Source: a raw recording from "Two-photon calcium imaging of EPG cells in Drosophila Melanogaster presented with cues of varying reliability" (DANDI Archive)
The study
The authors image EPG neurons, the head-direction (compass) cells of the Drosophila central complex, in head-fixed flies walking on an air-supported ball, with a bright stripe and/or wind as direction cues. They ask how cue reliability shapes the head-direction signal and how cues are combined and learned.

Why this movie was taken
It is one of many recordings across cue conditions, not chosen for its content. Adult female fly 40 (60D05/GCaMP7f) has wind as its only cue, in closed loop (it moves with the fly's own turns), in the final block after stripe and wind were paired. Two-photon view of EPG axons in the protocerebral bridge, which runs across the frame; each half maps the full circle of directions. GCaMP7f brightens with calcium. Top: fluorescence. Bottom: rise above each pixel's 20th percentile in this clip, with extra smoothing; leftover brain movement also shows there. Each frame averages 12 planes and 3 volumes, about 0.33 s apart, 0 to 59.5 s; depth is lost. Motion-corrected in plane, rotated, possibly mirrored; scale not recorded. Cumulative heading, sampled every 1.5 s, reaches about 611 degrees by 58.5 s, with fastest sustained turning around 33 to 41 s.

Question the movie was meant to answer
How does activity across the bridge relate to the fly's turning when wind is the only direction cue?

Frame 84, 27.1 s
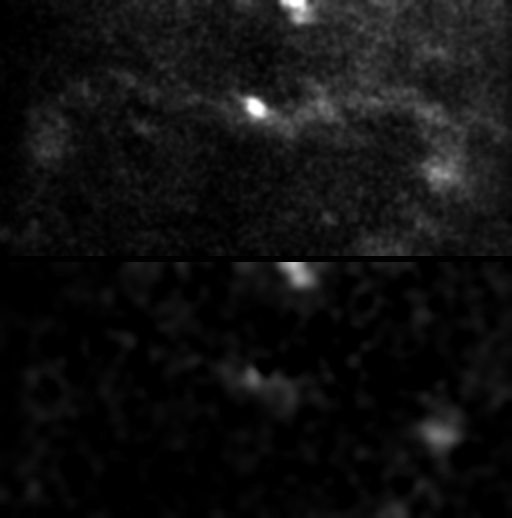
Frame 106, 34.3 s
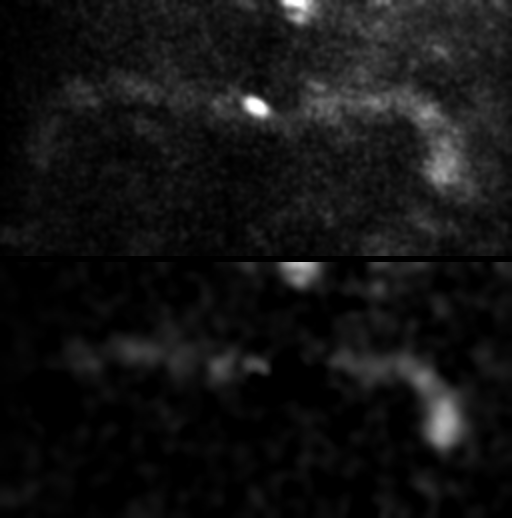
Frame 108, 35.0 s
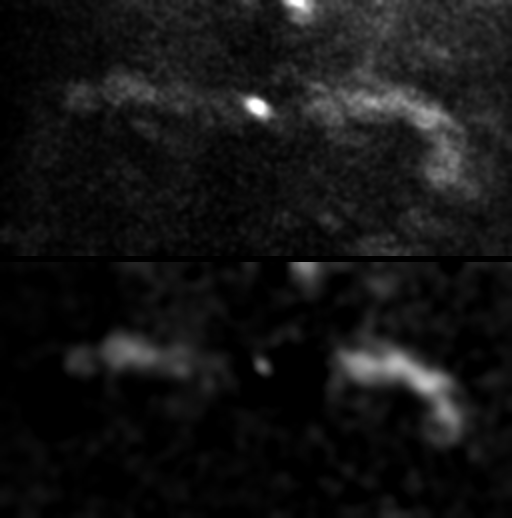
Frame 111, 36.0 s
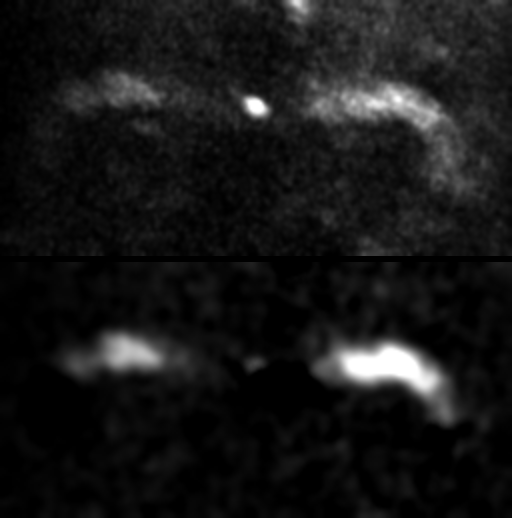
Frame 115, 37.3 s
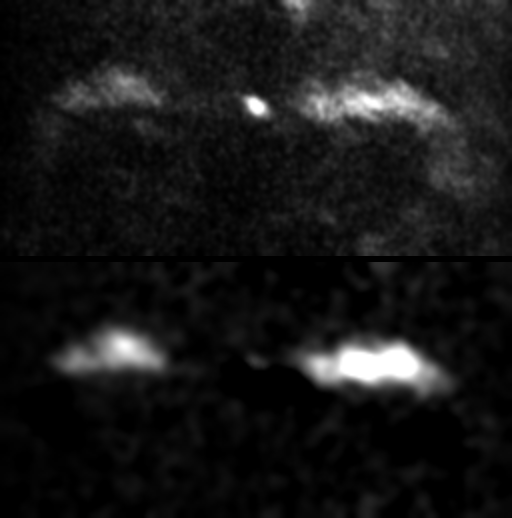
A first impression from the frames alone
The compass recovers turns it had missed, which pure turn integration cannot do. Seen: the bump barely moves over 27-33 s while the fly turns about 60 degrees, then moves about 90 degrees for about 40 turned. It lags again at 37.9-40.2 s, then shifts about 75 degrees for less than 20 turned at 40.5-42 s. The pattern at 37.3 s, after roughly one full turn, closely resembles the one at 0.0 s, with the same core glomeruli and the same two-part patch in the weaker half. Established: a network that only integrates angular velocity keeps no record of turns it failed to register. Inference: recovering nearly the right amount implies a correcting signal, most plausibly wind through ring neurons, acting intermittently. Notes 10 and 11 credited PEN drive with making up the lag, but PEN alone would need a gain well above one by coincidence. The main alternative is that the lag is partly a readout artefact of dim glomeruli near the midline.

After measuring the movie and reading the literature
Fly compass stalls, then jumps during turning
In one fly with only wind to guide it, the brain's compass signal sat almost still while the fly slowly turned about 60 degrees and then leapt about 90 to 160 degrees, but stalls this long are expected from ordinary noisy turn tracking and there is no evidence that the leap was a deliberate correction.

The tests that could settle this claim, wind off and open-loop wind jumps in the same flies, cannot be run here: no such movie was available. The tests that could be run came out against it or were inconclusive.

What is seen: during 27-33 s the fly turned 62 degrees while both copies of the bump stayed put or slid slightly back; in the next 1.5 s the bump moved 88 to 159 degrees for 47 turned. This held in 12 of 12 readouts and in a joint gain-amplitude-phase fit. Simulated perfect tracking, blurred by unequal gains and slow calcium, made no such stall. So one of the two claimed events is firm. The other is not: its lag and even its direction change with the decoder, five of 12 readouts giving a backward shift. The return to the start pattern is approximate, matching better about 55 degrees later.

Does a leap repay missed turns? The first reduced the error, but others overshot, and a 120-degree turn at 49.5-58.5 s went unregistered for nine seconds. In 3 of 3 wind movies, dependence on prior error was no stronger than in a pure turn integrator with shuffled noise (P=0.13, 0.06, 0.29). Under a fixed rule, only 1 of 8 stalls was followed by an excess leap, and in this fly's two movies the stalls were no more common than the integrator gave. That rule misses the main movie's own leap because it ends the stall at 30 s. Another fly had more stalls than expected in one readout (P=0.03) and a borderline stall-then-leap. These tests have little power and reuse the observed leaps as noise, so a correction is unproven rather than excluded.

I first favoured a warped wind map, because two stalls share a bridge position and a similar release heading. Predicting the second pass from the first barely beat a constant offset (45 against 53 degrees), so that too is unsupported. The cause of the uneven motion is untested.

Could processing make it? Averaging three volumes cannot make a six-second stall. Averaging 12 planes loses depth and mixes glomeruli, and depth motion was not corrected here; I could not test either. The clip was chosen as the most-turning of three stretches, which favours large leaps, and heading is known only every 1.5 s.

The nearest opened paper predicts stalls in small ring networks and saw no apparent sign in darkness; another saw them only in its model. The source paper's analyses that I read are block-level. What remains new is one firm stall-and-leap in one fly.

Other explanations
1. Correcting signal from wind through ring neurons (first reader), ~12%. For: the first leap cuts the error from -91 to -17; rec_15981991 at 22.5 s, -36 to +8. Error coefficients are -0.31, -0.35, -0.18 and beat a time-shift null in 3 of 3 (P 0.00, 0.00, 0.04), but any integrator beats that null. Against: integrator surrogate not beaten in 3 of 3; other leaps overshoot (-45 to +51, -77 to +62, -58 to +79); 120 deg unregistered for 9 s. Low power (39 steps per movie), so not excluded.
2. Speed-dependent turn drive, ~13%. For: main gain 0.71-0.75 at 5-25 deg/s, 1.09 above 25; in rec_15981974 the bump moved ~200 deg for ~98 turned, so gain above one does occur, though cues were present. Against: no trend in rec_15981991 (1.04, 0.96, 1.08), and rec_15981983 is irregular (1.85, 0.18, 0.57).
3. Readout or calcium artefact, ~10% for event 1, ~40% for event 2. Simulated perfect tracking with fitted gains and 0.3-1.5 s decay stays within about 30 deg of heading and makes no stall. Not simulated: loss of depth or uncorrected depth motion.
4. Heading misalignment: best lag 0.3-1.0 s, broad; too short for a 6 s stall.

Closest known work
PMC11537979 (opened; Noorman et al. 2024), nearest: predicts that a small, poorly tuned ring network fails to integrate slow turns, drifts to preferred places and moves unevenly; reports no apparent sign of these in several flies in darkness, and notes fly-on-ball limits. Same: stall during slow turning, uneven motion. Differs: wind cue, bridge, one clip. What is left as new is one robust stall-and-leap under wind, with no shown cause.
PMC5440168 (opened; Turner-Evans et al. 2017): model bump gets 'stuck' for small turns, which they did not observe in imaging; E-PG drift and larger low-frequency shifts in darkness.
PMC12321575 (opened): same dataset; ring input plus noisy self-motion model.
PMC7507644, PMC8115876, PMC4704792: tried, not in the open collection, unread.
PMC11065082: abstract only; theory of explicit error coding for gain recalibration.

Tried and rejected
Warped fixed map of heading as main explanation: demoted after a check (45 vs 53 deg). Fixed anatomical sticky spot: main dwell peaks differ between the two blocks of the same fly, but the traced midlines were not registered to each other, so this is weak. Raw-weighted phase: diverges after 41 s. Lag scan on a wrongly wrapped trace: redone. Calcium decay plus unequal gain for event 1: rejected. Time-shift null for error correction: unfair, replaced. rec_15981983 leaps near 11, 34 and 50 s fall at low vector strength (a check plot), so direction may be a wrap error. Single-event leap size against error: five 1.5 s steps over 55 deg in main, too few to test.

